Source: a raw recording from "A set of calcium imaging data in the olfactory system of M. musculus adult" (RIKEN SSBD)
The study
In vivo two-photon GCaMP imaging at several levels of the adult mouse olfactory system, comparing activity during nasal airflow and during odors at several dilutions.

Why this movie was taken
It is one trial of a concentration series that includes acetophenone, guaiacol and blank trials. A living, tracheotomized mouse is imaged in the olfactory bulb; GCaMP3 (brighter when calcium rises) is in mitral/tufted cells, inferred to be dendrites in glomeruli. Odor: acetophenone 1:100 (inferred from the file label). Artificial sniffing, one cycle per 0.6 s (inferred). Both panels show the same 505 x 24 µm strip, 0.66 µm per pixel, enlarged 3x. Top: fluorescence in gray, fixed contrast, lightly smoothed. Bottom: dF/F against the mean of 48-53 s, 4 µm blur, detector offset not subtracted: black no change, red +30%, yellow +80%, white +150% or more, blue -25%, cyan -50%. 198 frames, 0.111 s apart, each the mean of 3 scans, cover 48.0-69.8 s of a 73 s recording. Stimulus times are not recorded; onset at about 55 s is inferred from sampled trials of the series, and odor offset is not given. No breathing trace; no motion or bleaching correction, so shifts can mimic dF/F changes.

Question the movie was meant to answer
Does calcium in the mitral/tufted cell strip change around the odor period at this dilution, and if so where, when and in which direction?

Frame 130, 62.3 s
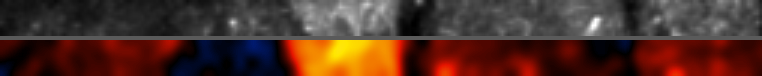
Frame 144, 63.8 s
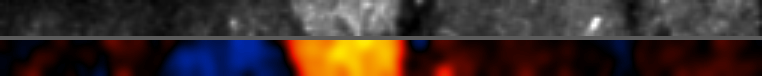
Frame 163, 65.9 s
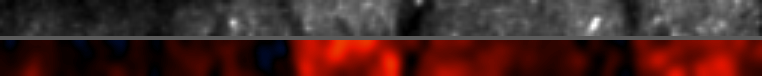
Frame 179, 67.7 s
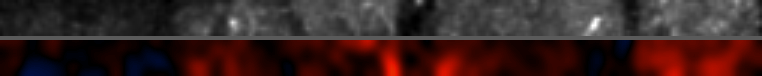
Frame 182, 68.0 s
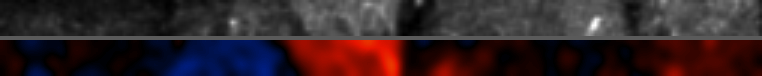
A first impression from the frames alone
A stretch silent during the main response switches on after it and stays active to the end. Seen: these dendrites are near or slightly below baseline from 55 to 61 s, then rise together at about 62.2-62.3 s and keep rising with each sniff, with highs of roughly 15-23% and an elevated mean until 69.8 s. Their ripple is also several times larger than before the odor, so this is more than a shifted baseline. The onset follows the late-recruited group's collapse by about a second. Inference: rebound after weak inhibition, an odor-offset response, or airflow input with its gain raised. The last is attractive because both ripple and mean rise. The notes report the same in the 1:300 trial and little in the blank.

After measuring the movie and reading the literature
A quiet olfactory patch brightens after odor ends
In one mouse, a patch of olfactory bulb that is quiet during acetophenone becomes brighter and pulses more with each artificial sniff once the odor ends, for at least seven seconds in the two strongest of three dilutions, but why is not settled.

The proposed cause cannot be decided from these files: odor duration, airflow and inhibition were never varied, and the one gain test I could run gave a mixed answer.

What is seen is solid for the two stronger stimuli. In an artificially sniffing mouse, acetophenone excites one stretch of mitral/tufted dendrites strongly (C), suppresses another (B) and leaves the stretch beyond the second dark gap (E) about 5% below baseline, with its sniff ripple nearly gone. Within the first few sniffs after odor end, E rises and plateaus at +21 to +24% (dF/F panel +12 to +14%) until the excerpt stops. The same follows 1:300 (+18 to +23%). After 1:2700 there is only a small, fading rise, and the one blank has no step, though it drifts up to +7%. So 2 of 3 acetophenone trials, 0 of 1 blank, one mouse. Nearly all E pixels brighten, neighbours do not, and measured shifts are too small.

The ripple also grows, 4.5-fold (3.3-6.5) and 2.4-fold (1.8-3.0), but not significantly at 1:2700. I first read this as increased gain for airflow. Three measurements weaken that. Across odor-free windows E's ripple already goes with its mean (Spearman 0.90, n = 17). Measured above the level during odor, ripple per unit mean falls in 3 of 3 trials. And the main trial began with an unusually small ripple, so against the blank the excess is only 1.3-1.8-fold. In favour, 6 of 6 windows after 1:100 and 1:300 exceed the ripple-mean line by 2-4 SD, but 3 of 3 after 1:2700 do not. Phase is also less decisive than I thought: it is delayed about 20-26 degrees, in the same direction as weak guaiacol drive of E.

The modest reading is therefore a sustained offset- or rebound-type rise in excitability, carrying the sniff rhythm up with it (50%). A specific gain change gets 25%, residual odor or contamination 20%. Simple rebound does not explain why B, far more inhibited, returns without overshoot; lingering odor does not easily explain E being high at 1:300 while C is below baseline. Stronger airflow is excluded by B's unchanged ripple.

OFF responses and rebound after inhibition are in print for juxtaglomerular neurons (PMC3578271), and slow odor clearance is a known confounder (PMC6597857). What remains new is the >7 s duration in M/T dendrites with a larger sniff ripple. The likely source paper could not be read. Deciding tests: vary odor duration, stop airflow after odor, record >30 s after offset, measure odor at the nose, and image sensory axons in this glomerulus.

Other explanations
1. Gain of airflow-driven responses specifically raised (25%). For: after 1:100 and 1:300, 6 of 6 windows have more ripple than the odor-free ripple-mean line predicts (2.1-4.1 SD); airflow itself did not grow (B ripple x0.90, 0.84, 1.02). Against: 3 of 3 windows after 1:2700 lie below the line; the line is extrapolated for 1:300 and pools trials with different planes and baselines; ripple/(mean-floor) falls in 3 of 3.
2. Residual odor or valve contamination weakly driving E (20%). For: post-odor phase is delayed by 19 deg (-36 to -2) at 1:100 and 26 deg (-51 to +5) at 1:300, the same direction as weak guaiacol drive (-8 deg at mean 0.210, -46 deg at 0.288; E after 1:100 is 0.256). C stays raised until 68 s at 1:100. Against: at 1:300 C is -3 to -27% while E is +19 to +21%; 1:2700 odor itself does not excite E.
3. Disinhibition because C falls below baseline (2%). Against: at 1:100 C is above baseline while E is high; at 1:2700 C is about -25% but E only about +5%.
4. Slow excitability drift (2%). For: blank drifts to +7%. Against: timing in two trials.
5. Motion, focus, bleaching, display (1%): see observation details.

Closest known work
Nearest: PMC3578271 (passages read). Two-photon imaging of juxtaglomerular neurons: OFF responses shown to follow odor offset by varying duration, and 4 of 7 inhibited neurons rebounding above the prestimulus rate. Same: quiet or inhibited during odor, more active after. Differs: juxtaglomerular cells, transient OFF calcium responses. What is left as new here: M/T dendrites, an elevation of >7 s, larger sniff ripple, in 2 of 3 dilutions in one mouse.
PMC6397952 (passages read): M/T cells signalling concentration decreases, ON/OFF-like; spikes, single-sniff scale.
PMC8059884 (passages read): M/T suppression in glutamate and calcium; increases returning slowly after offset, but in responses excited by odor.
PMC6597857 (passages read): artificial inhalation; transients just after odor ascribed to incomplete clearance, the relevant caution.
PMC3610170 (passages read): apparent offset responses caused by sniff bursts in awake mice; here sniff pacing is unchanged.
PMC7378796 and PMC13116878, passages read: sniff-locked and airflow-dependent basal activity.
PMC4219419, PMC11908152, PMC3027679: opened, my offset/rebound words not matched. PMC5719977: no useful match.
Patterson et al. 2013 on an odor 'afterimage' is a lead from memory; not found.

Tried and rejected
Could display or averaging have made it? dF/F blur and baseline choice: no, the gray panel shows the same. Averaging 3 scans (0.111 s) leaves 5.4 samples per 0.6-s sniff, enough for the ripple, and is the same before and after. The hidden black point inflates percentages but cannot create the rise. The 48.0-69.8 s excerpt does limit it: the end of the rise and any start-of-airflow effect are not visible. The strip shows only five patches, and a pure depth shift is not directly measurable, though it would have to spare the neighbours.
Rejected: lateral motion; stronger airflow (B ripple unchanged); release from C; 'keeps rising with each sniff'; rebound proportional to inhibition (B does not overshoot).
Withdrawn after a check: 'ripple rising more than the mean proves gain' and 'preserved phase excludes residual odor'. Also against me: blank raw ripple is not far below post-odor values; 1:2700 ripple change is not significant; the blank's pre-odor brightness is higher than in the odor trials for A-E (for example A 0.174 against 0.062), so it is an imperfect control. Spatial likeness of the E rise across trials (r 0.42-0.69 between acetophenone trials, 0.22-0.28 with blank, 0.37-0.53 with the guaiacol response) was not leaned on. Patch A after 1:2700 also rises (+16 to +28%, ripple x1.6), but with no repeat.

